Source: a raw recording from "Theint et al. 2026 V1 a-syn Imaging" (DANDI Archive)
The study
Lewy body dementias involve alpha-synuclein aggregates in cortical neurons and impaired visual perception. The authors injected primary visual cortex (V1) of Thy1-jRGECO1a mice with alpha-synuclein pre-formed fibrils, which seed aggregates, or a control solution, and imaged the awake mice through a cranial window over the following months.

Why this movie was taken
It is one of many recordings of spontaneous or visually evoked activity; it was not chosen for what it shows and may be uneventful. Awake head-fixed mouse, upper layers of V1, 5 months after injection; which injection is not stated. Two-photon imaging of jRGECO1a, a red calcium indicator that brightens when neurons and their processes fire; aggregates are not reported. Left: fluorescence, fixed contrast. Right: same field, dF/F against each pixel's 30th percentile in this clip, black 0% to white +67%, smoothed; faint flickering grain is photon noise. By protocol, gratings drifting in one of 8 directions appear to the opposite eye for 1 s, with 3 s gray between; onsets and directions are not in the file. The clip is a 59.6 s excerpt, 150 frames, 0.4 s apart, each averaging 4 raw frames (10 Hz). Pixels 1.1 µm. Frames rigidly aligned; motion in depth remains; no bleaching correction.

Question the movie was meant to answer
Which neurons change their calcium signal during grating presentation, when, and how strongly?

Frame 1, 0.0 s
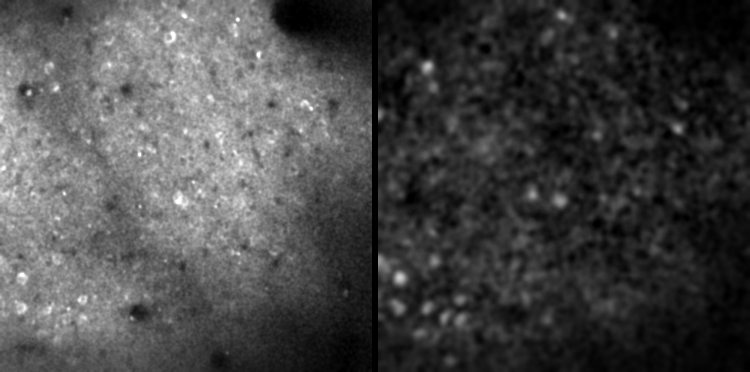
This is a patch of upper-layer mouse V1, where Thy1-driven jRGECO1a fills mainly excitatory pyramidal neurons and their processes. A few somata appear as bright rings, because the indicator largely stays out of the nucleus. They sit in a hazy neuropil of dendrites and axons too fine to resolve. Small dark holes are probably unlabelled cells or vessels cut across, and the broad dark areas probably lie under surface vessels. Some tiny bright dots may be processes, or indicator stored in lysosomes, as reported for these mouse lines [PMC6181368].

When a neuron spikes, calcium enters through voltage-gated channels and the indicator brightens within tens of milliseconds. It then fades fast: half-decay was 110-180 ms in V1 of anesthetized Thy1-jRGECO1a mice [PMC6181368] and 390 ms with viral expression [PMC4846379]. In healthy V1, many pyramidal cells prefer particular grating directions, while locomotion and arousal scale their firing. Fibril-seeded aggregates might alter this balance, but neither treatment nor aggregates can be read here.

At this moment a group of neighbouring somata at the lower left is above baseline, with one strongest, along with a pair near the centre and a few scattered cells. The neuropil is not quiet: its diffuse signal is about 10% above baseline, so many axons and dendrites are probably active too. One frame cannot separate a grating response from spontaneous activity.

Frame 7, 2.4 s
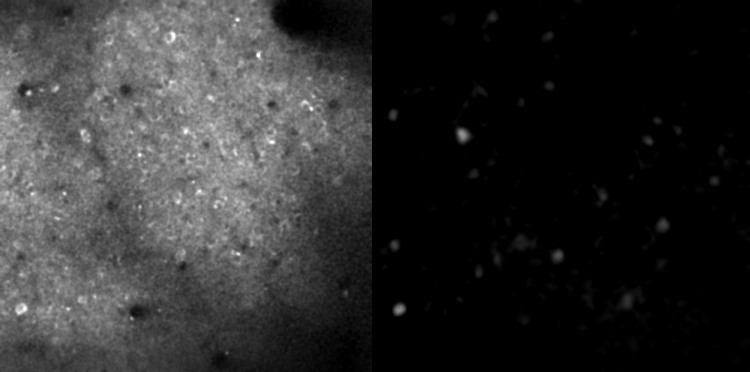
Pyramidal neurons fire in a staggered relay rather than as one synchronous volley. The lower-left cluster strengthens at 0.4 s, when a soma right of centre also flares and the neuropil peaks about 15% above baseline. By 0.8 s several upper-left cells and one near the top have joined. Most of the cluster fades by 1.2 s, while two left-side somata stay bright to 1.6 s, probably through repeated spikes. A neighbour between them lights up at 1.6 s and is still raised at 2.4 s. One lower-left soma brightens again after fading, consistent with fresh spiking.

Differing tuning or shared local input could spread activity this way. A grating onset near 0.4-0.8 s is possible, but a spontaneous episode fits equally well.

At 2.4 s the diffuse neuropil signal drops from 9% above baseline to 6% below, almost equally everywhere. The tiny bright dots keep their contrast, which defocus should blur and dimmer illumination should reduce, so shared axonal and dendritic activity has probably fallen across the field. Such coherent neuropil swings are known in V1 [PMC5519560]. The few somata still raised against this quiet background have probably fired.

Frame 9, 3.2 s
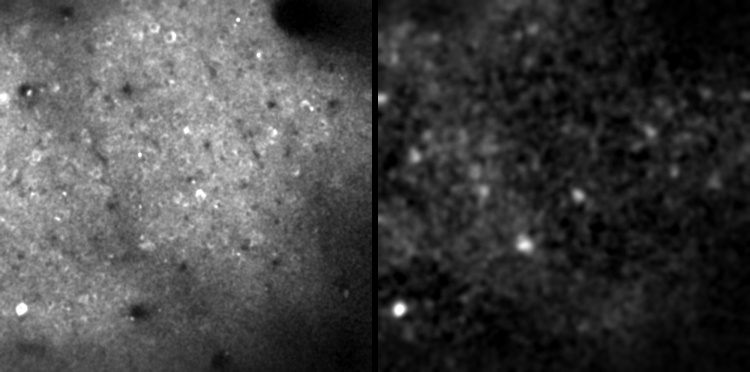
A small set of pyramidal neurons fires strongly as the field comes back from its low state. The lower-left soma is the clearest case: its ring weakens at 2.8 s, then becomes a solid bright spot at 3.2 s, well above its 2.4 s level, as expected of a spike burst. Somata left of centre, near the centre and at the left edge also brighten sharply, while the upper-left cell that led at 2.4 s has faded.

The neuropil rises from 5% below baseline to 9% above it in a single 0.4 s step, most strongly at the upper left. The fine structure of the tissue stays the same through the low state and the return, so renewed axonal and dendritic activity is a better explanation than movement in depth. Arousal or a movement could drive such a network-wide return, but behaviour is not recorded here.

Gratings start 4 s apart, so this burst and the 0.4-0.8 s episode cannot both be onset responses; at least one was probably spontaneous, behaviour-linked or tied to another part of the stimulus cycle.

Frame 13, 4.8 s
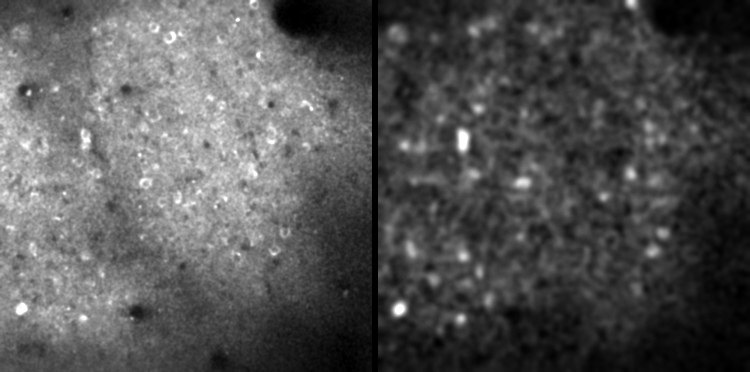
Pyramidal neurons keep firing in turn until a wider, scattered set is recruited at 4.8 s. By 3.6 s the lower-left soma has dropped from a solid spot to a faint ring, while one soma near the top and one at the upper right flare. Both have largely faded by 4.0 s, when a different right-side neuron begins a rise that peaks at 4.4 s, probably from repeated spikes.

The neuropil builds over the same interval, from 9% above baseline at 3.2 s to 18% at 4.8 s, its highest so far and similar in every region. Shared input is probably growing across this patch of cortex.

At 4.8 s the right-side neuron is dim, while the lower-left soma is strongly bright again and its lower-left neighbours are raised too. An elongated signal left of centre, perhaps two touching somata, appears along with many weaker cells. The same lower-left cells led the 0.4-0.8 s episode, so a grating onset every 4 s could drive them, but two episodes cannot establish that rhythm. Faint horizontal streaks suggest slight sideways jitter, so the weakest newcomers are uncertain.

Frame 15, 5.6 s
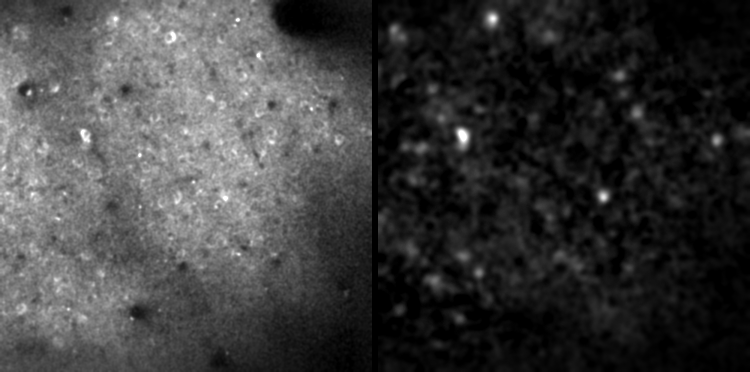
The broad recruitment at 4.8 s collapses within 0.8 s, leaving a few pyramidal neurons still firing. The lower-left soma fades through 5.2 s to near baseline by 5.6 s, as expected when spiking stops and calcium is cleared. A soma right of centre runs later: weak at 4.8 s, it peaks at 5.2 s and stays bright while its surroundings darken, so real spiking is the best explanation. A cell near the right edge also appears at 5.2 s, and one at the upper left flares only at 5.6 s.

The elongated signal left of centre shortens from its lower end to one compact bright soma, which supports two touching cells, one outlasting the other.

The neuropil dims stepwise across the field, from 18% above baseline to 11% and then 5%. Each drop is no faster than the clearance of single-cell bursts here, so fading shared axonal and dendritic activity can explain it. Cells that seem to vanish have probably just stopped firing as that input declined. The staggered timing fits tuned or spontaneous firing equally well.

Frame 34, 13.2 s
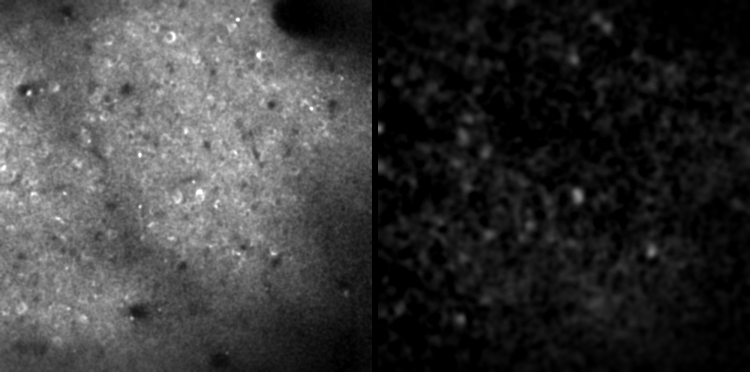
Pyramidal activity settles into sparse firing, with small, changing sets of neurons taking turns between two dips in neuropil activity. The bright soma left of centre is still raised at 6.8 s and gone by 8.0 s; bright for about 2 s, it probably fired repeatedly. The strongest burst is at the right edge at 6.4 s, and two somata below left of centre follow at 6.4-6.8 s. A neuron right of centre fires at 8.0 s, a central one at 8.4 s and again more weakly at 12.4-13.2 s, and a left-side one at 11.6 s.

The neuropil dips field-wide at 10.4 s, then rebounds in one step to 12% above baseline at 11.2-11.6 s, before dimming again by 12.8 s. The whole patch shares this swing, so common input or arousal is probably waxing and waning.

The lower-left soma of 0.8 and 4.8 s brightens again at 9.2 s, and two of its neighbours at 12.0 s. Those times roughly continue a 4 s rhythm, so grating drive becomes plausible for this small cluster, although the field as a whole shows no common response.

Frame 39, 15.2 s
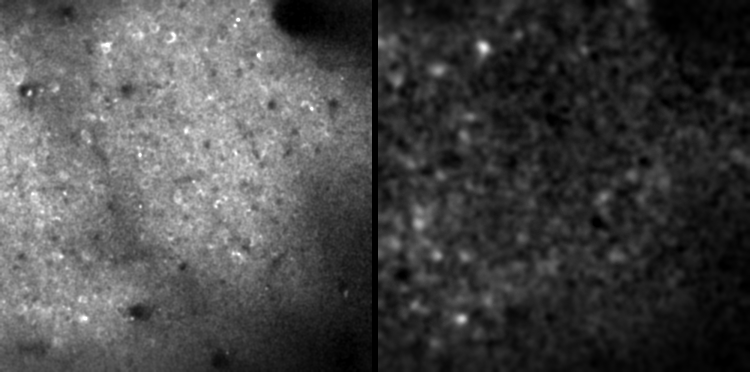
Pyramidal neurons continue their sparse turn-taking until 15.2 s, when a wider set brightens, mostly on the left. The central soma raised at 13.2 s has largely faded by 13.6 s. The lower-left soma flares at 13.6 s and drops within 0.4 s, consistent with a brief burst, about 4 s after its burst at 9.2 s. Two left-side somata raised at 13.6 s outlast it to 14.0 s, so they probably fired longer.

A soma near the top rises at 14.4 s and stays bright at 14.8 s while nearly the whole field falls below baseline, so its spiking runs against the network's lull. At 15.2 s it is dim, while an upper-left soma turns solidly bright and a lower-left one brightens strongly.

The neuropil rebounds with them in one step, from 4% below baseline to 11% above. The tissue's fine structure is unchanged through the lull, so many cells and processes probably become active together again.

Field-wide rises at 0.4, 4.8, 11.2 and 15.2 s are irregularly spaced, so they look spontaneous or arousal-linked rather than timed by gratings.

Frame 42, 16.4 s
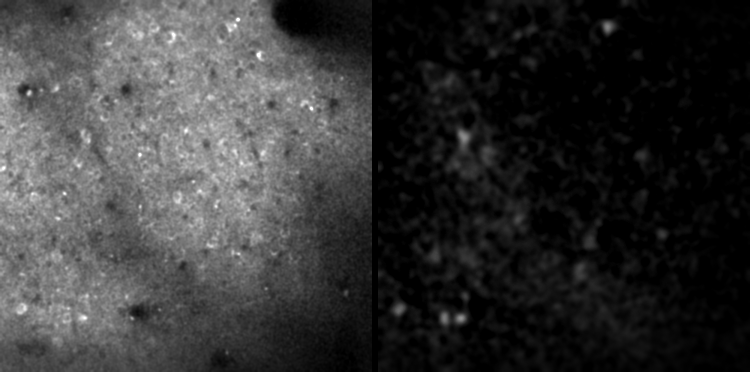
The wide 15.2 s recruitment breaks up within 0.4-0.8 s, and a smaller, mostly different set of pyramidal neurons takes over. The upper-left soma loses most of its signal by 15.6 s. Strong bursts in this field roughly halve in each 0.4 s frame, so the end of its spiking largely accounts for the drop. Two mid-left somata outlast it to 15.6 s, then fade by 16.0 s.

A lower-left soma falls to near baseline by 16.0 s and rises again at 16.4 s while the tissue around it darkens, consistent with another burst. Its immediate neighbour, the cell nearer the lower-left edge and one near the top appear at 16.0 s and persist, which suggests sustained spiking; a soma left of centre strengthens at 16.4 s. The lower-left trio last peaked about 4 s earlier, at 12.0-13.6 s, so a recurring drive such as a grating could be recruiting them again.

The neuropil dims stepwise from 11% to 2% above baseline, and furthest at the upper right. Shared input is probably fading unevenly across the patch.

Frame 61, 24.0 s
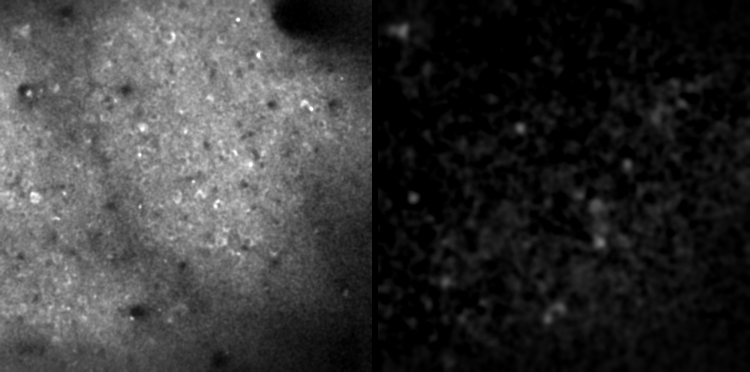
Pyramidal neurons keep firing in small, changing sets, and the lower-left-edge soma fires two long bursts 4 s apart. It is strong at 16.8-17.2 s and still bright at 17.6 s, when the right side has gone dark, then bursts again at 20.8-21.2 s and is fading by 21.6 s. Having also peaked at 0.8, 4.8, 9.2 and 13.6 s, it now follows the spacing of the gratings for six cycles. Grating-driven firing is therefore likely. Answering every cycle, it would be only weakly selective for direction.

Other cells ignore this rhythm. A wide left-side set brightens at 18.4 s, weakens by 18.8 s and is mostly faint by 20.0 s. A right-side soma bursts at 20.8 s, two at the top flare at 21.6 s, and a left-side soma stays raised from 21.2 to 23.6 s, probably by repeated spiking. It remains visible at 22.4 s while the neuropil falls 5% below baseline, so that lull was not complete silence. Another left-side cell and one right of centre join at 22.8 s, and by 24.0 s most have dimmed as calcium clears.

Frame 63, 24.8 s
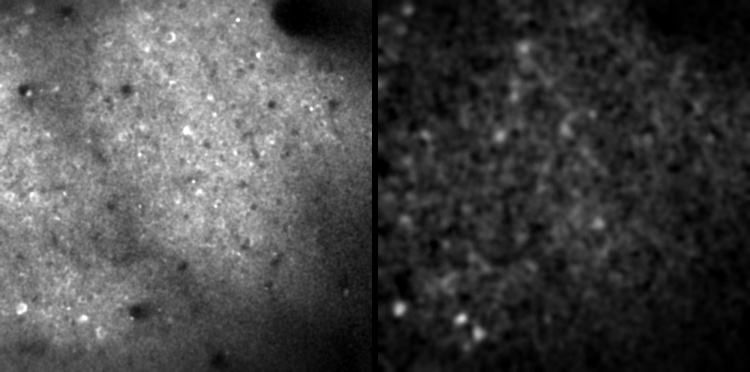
Three pyramidal neurons at the lower left fire strongly as the neuropil rebounds from a shallow dip. Two neighbouring somata are already weakly raised at 24.4 s, while the surrounding neuropil is still below baseline, then become solid bright spots at 24.8 s; a third, nearer the left edge, appears only then. The pair's early rise shows that they are not merely following the field, and shared local input could recruit them together.

The edge cell has now peaked every 4 s or so from 0.8 to 24.8 s, seven cycles running, and one of the pair has also recurred near that phase. A response to each grating is the likeliest explanation, although stimulus times are not available to confirm it.

Near the centre, one soma weakly raised at 24.0 s peaks at 24.4 s and is gone by 24.8 s, consistent with a brief burst.

The neuropil rises from 2% below to 11% above baseline in one step. Its rises have come at irregular intervals, so added synaptic or arousal-linked activity is more plausible for the field as a whole than a grating.

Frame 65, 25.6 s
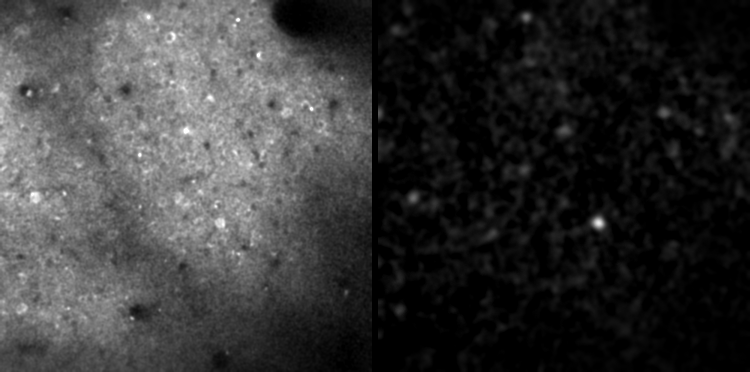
Activity passes from the lower-left trio to a single pyramidal neuron below and right of centre. That soma is weakly raised at 24.8 s, brighter at 25.2 s and strongest at 25.6 s, turning solidly bright while its surroundings darken. One spike would peak within a frame and then fade, so this climb probably reflects repeated spikes adding calcium faster than the cell clears it.

The trio, by contrast, winds down in sequence: one soma is lost by 25.2 s, its neighbour is weaker then and gone by 25.6 s, and the cell nearest the edge lasts longest. If shared input recruited them, their spiking probably ended at different times. Two somata near the top flare at 25.2 s, and only one remains, faintly, at 25.6 s. A left-side soma rises modestly.

The neuropil dims in two steps, probably as diffuse synaptic input fades. The climbing cell has not shown the 4 s recurrence of the lower-left edge cell, so a grating of its preferred direction or spontaneous firing fits equally well.

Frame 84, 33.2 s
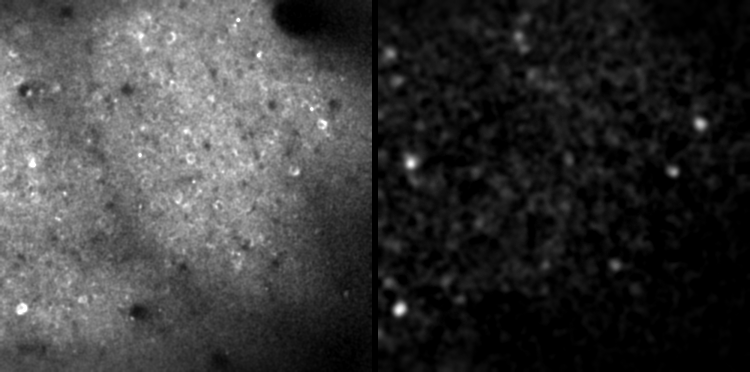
Pyramidal neurons alternate between sparse firing and quiet, and the interval holds the strongest single burst so far. The climbing soma is gone by 26.4 s, as expected once spiking stops and calcium clears. A scattered set replaces it, then almost disappears by 28.0 s. The lower-left edge cell bursts at 28.8 s with a neighbour, continuing its recurrence about every 4 s. One upper-left soma raised at 26.8-27.2 s is raised again at 29.6 s, consistent with a second burst.

The neuropil stays near or just below baseline from 30.0 to 32.8 s. Within this lull a right-side soma turns intensely bright at 31.2 s, roughly halves in each of the next two frames, and bursts again at 32.8 s. A single cell can therefore fire strongly while most of the network is quiet.

A lower-left soma is still raised at 32.0 s. By 33.2 s it has faded, while the edge cell is solidly bright again alongside a left-side soma and two right-side cells. The edge cell's timing favours grating drive; for the others a common onset remains unproven.

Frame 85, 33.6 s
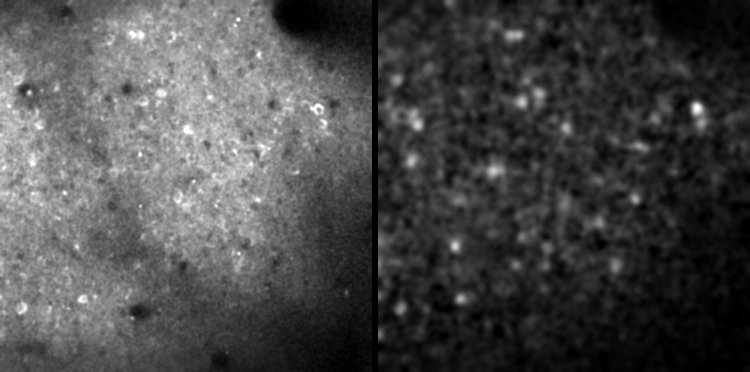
Signal passes from the few strongly active pyramidal neurons to a wider set across the left, centre and top as the neuropil brightens. The lower-left edge cell drops from a solid spot to a faint ring, and the left-side soma also weakens but stays above baseline, consistent with their bursts ending and calcium clearing. Of the two right-side cells, one is nearly lost while the other dims as an adjacent ring, inconspicuous before, becomes the strongest signal there. A soma at the lower left also brightens sharply.

The neuropil rises from 4% to 12% above baseline in the same 0.4 s step and in every region, so the rebound at 33.2 s was only partial. The finest structures keep their contrast, so the new signal is probably real axonal, dendritic and somatic calcium, driven by arousal or other shared input. A short horizontal streak right of centre suggests slight sideways jitter, which could distort the weakest newcomers. The brighter newcomers have probably fired; the weaker ones cannot be read as recruited.

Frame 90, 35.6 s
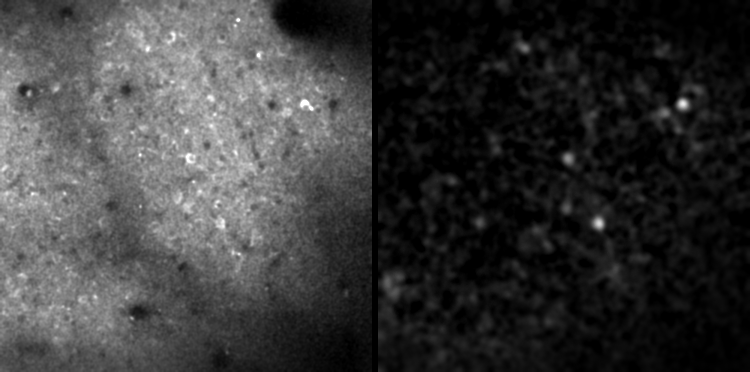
The wide activity of 33.6 s winds down over about 1.6 s as single pyramidal neurons fire strongly in turn, until a new small set appears. At 34.0 s a left-side and a central soma brighten sharply. Both then fade in steps, the central one still faint at 35.2 s. Its decline is slower than clearance after one brief burst, so it probably kept firing at a falling rate. An upper-central soma becomes the strongest signal at 34.4 s, is clearly weaker at 34.8 s and almost gone by 35.2 s, consistent with a brief, intense burst.

The neuropil stays 11-12% above baseline to 34.4 s and then dims over several frames, as expected when diffuse synaptic or arousal-linked activity subsides gradually.

At 35.6 s three somata, at the upper right, centre and right of centre, brighten while the neuropil falls further. The upper-right cell was already visible from 34.8 s, and all three rise against a darkening background, so new spiking is likely. Nothing ties them as a group to a grating onset.

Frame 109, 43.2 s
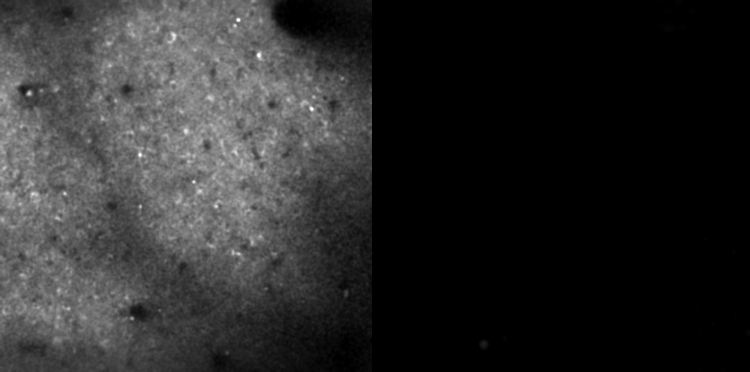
Pyramidal neurons fire in changing sets until 38.4 s, then the whole patch falls repeatedly into low-activity states. The three somata bright at 35.6 s have mostly faded by 36.8 s, and a lower-left group and scattered upper-left cells take their place. The lower-left edge cell is raised at 36.8 s, near its usual 4 s phase, and bursts more strongly off that phase at 38.0 s. A left-of-centre soma is the brightest cell at 38.0-38.4 s, with several near the top.

The neuropil then sinks to 10% below baseline by 39.2 s and nearly all somatic signal goes with it. It recovers fully by 41.2 s, most strongly at the upper right, with several somata firing at 41.2-41.6 s; the edge cell shows a weak peak at 40.8 s. Two left-side somata stand out at 42.0 s before further drops at 42.4 and 43.2 s, the last to 13% below baseline. The fine tissue structure survives each drop, so shared synaptic and dendritic activity has probably fallen. The spacing of these lows does not match the 4 s trials.

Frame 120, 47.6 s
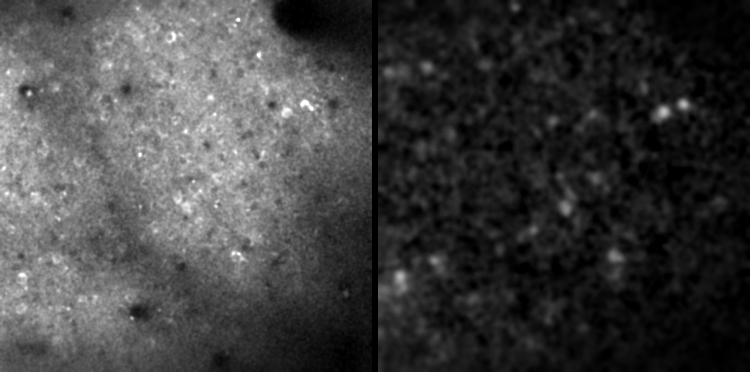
Pyramidal neurons return to sparse, shifting activity as the field recovers from its low state, and two upper-right neighbours end up among the strongest cells. At 44.0 s an upper-central soma is solidly bright while most others stay near baseline, so it is firing largely on its own. It has largely faded by 44.8 s, consistent with a brief burst, when a soma right of centre and one at the right edge stand out and the lower-left edge cell makes a weak rise in its usual 4 s phase. After a right-side burst at 45.2 s and a weak, scattered pattern at 45.6 s, an upper-left soma and several left-side cells brighten at 46.0 s, then give way by 46.8 s to a mostly different set toward the top and right.

One upper-right soma in that set peaks at 47.2 s and stays strong at 47.6 s, when its neighbour brightens beside it. Continued spiking is likely, with a later start in the second cell.

Neuropil at the upper right is 11% above baseline at 47.2 s while the upper left is slightly below, so input to this patch is not uniform. By 47.6 s the whole field is up.

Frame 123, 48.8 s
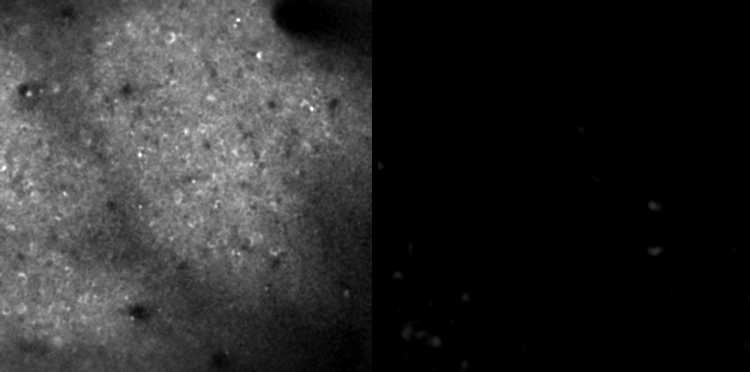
The neuropil slides into its deepest lull so far, and the fall spreads unevenly across the patch. At 48.0 s the signal is already near baseline at the upper right but still 10% above it at the lower left; by 48.4 s every region except the lower left is 6-7% below, and by 48.8 s the whole field is down about 11%. The fine structure of the tissue largely survives, so waning shared input that reaches neighbouring regions at different times is more plausible than a tilting brain.

At 48.0 s one of the two upper-right neighbours loses most of its signal and the other holds before fading at 48.4 s. Their loss is as fast as other bursts end here, so calcium clearance is enough to explain it.

The lower-left cells hold out longer. Two stay strong at 48.0 s, when a left-edge soma flares briefly, then dim by 48.4 s. Another nearby becomes the brightest there at 48.4 s as its surroundings darken, which favours real spiking. The lower-left edge cell shows no burst at its expected time.

This low state comes 5.6 s after the one at 43.2 s, so lulls do not follow the 4 s trials.

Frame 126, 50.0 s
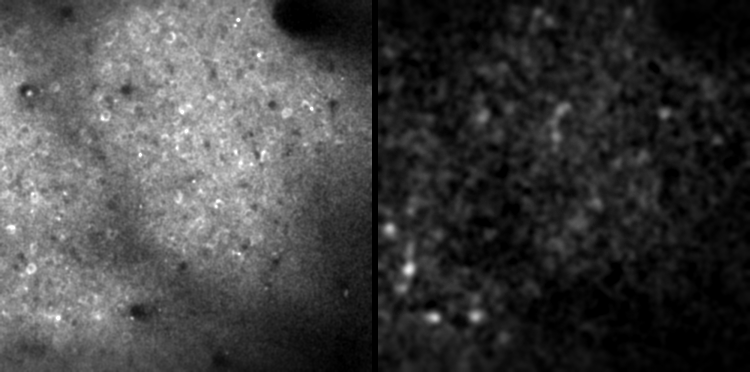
The lull bottoms out at 49.2 s, when the neuropil is 17% below baseline everywhere, then ends in one step at 50.0 s at 8% above, with several lower-left pyramidal neurons clearly active. The same rings and fine dots persist through the low state with nearly unchanged contrast, so the tissue has not left focus; axons, dendrites and most somata are probably at their least active. Baseline here is only the usual level, so it already includes ongoing activity. A cell at the lower-left edge rises at 49.6 s, against this background, which favours spiking.

At 50.0 s the neuropil rises by about a quarter or more in every region, yet most somata rise only weakly. Shared input has returned faster than most of these neurons can be seen to fire. Four somata at the left edge and lower left rise much more and have probably fired.

Lower-left cells have been active in most frames, so their presence at this rebound is not a special link to it. The sudden, field-wide return suggests arousal or another network-wide drive. No grating response can be identified.

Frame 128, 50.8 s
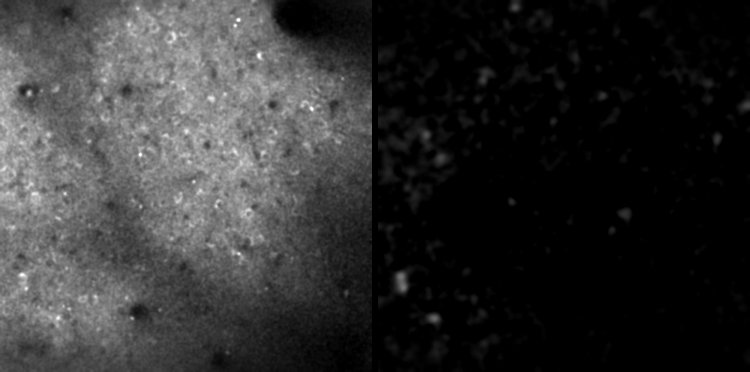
The network's return is brief: neuropil activity falls from 8% above baseline to 3% below within 0.8 s, and most somatic signal ends with it. By 50.4 s the strongest lower-left pyramidal neuron has lost about half of its signal, and by 50.8 s nearly all of it, the pace at which calcium clears after other bursts here. The centre and the area below it fall furthest by 50.8 s while the left stays less affected, again suggesting that shared input withdraws unevenly.

Individual neurons behave differently from this general loss. Beside the fading soma, an elongated signal nearer the edge, perhaps two touching cells, strengthens at 50.4 s and persists at 50.8 s, so renewed spiking is plausible. An upper-left soma flares only at 50.4 s, consistent with a brief burst. At 50.8 s a soma right of centre stands out weakly against the dark field.

This dip comes only about 2 s after the last began, fitting irregular network fluctuations better than 4 s trials.

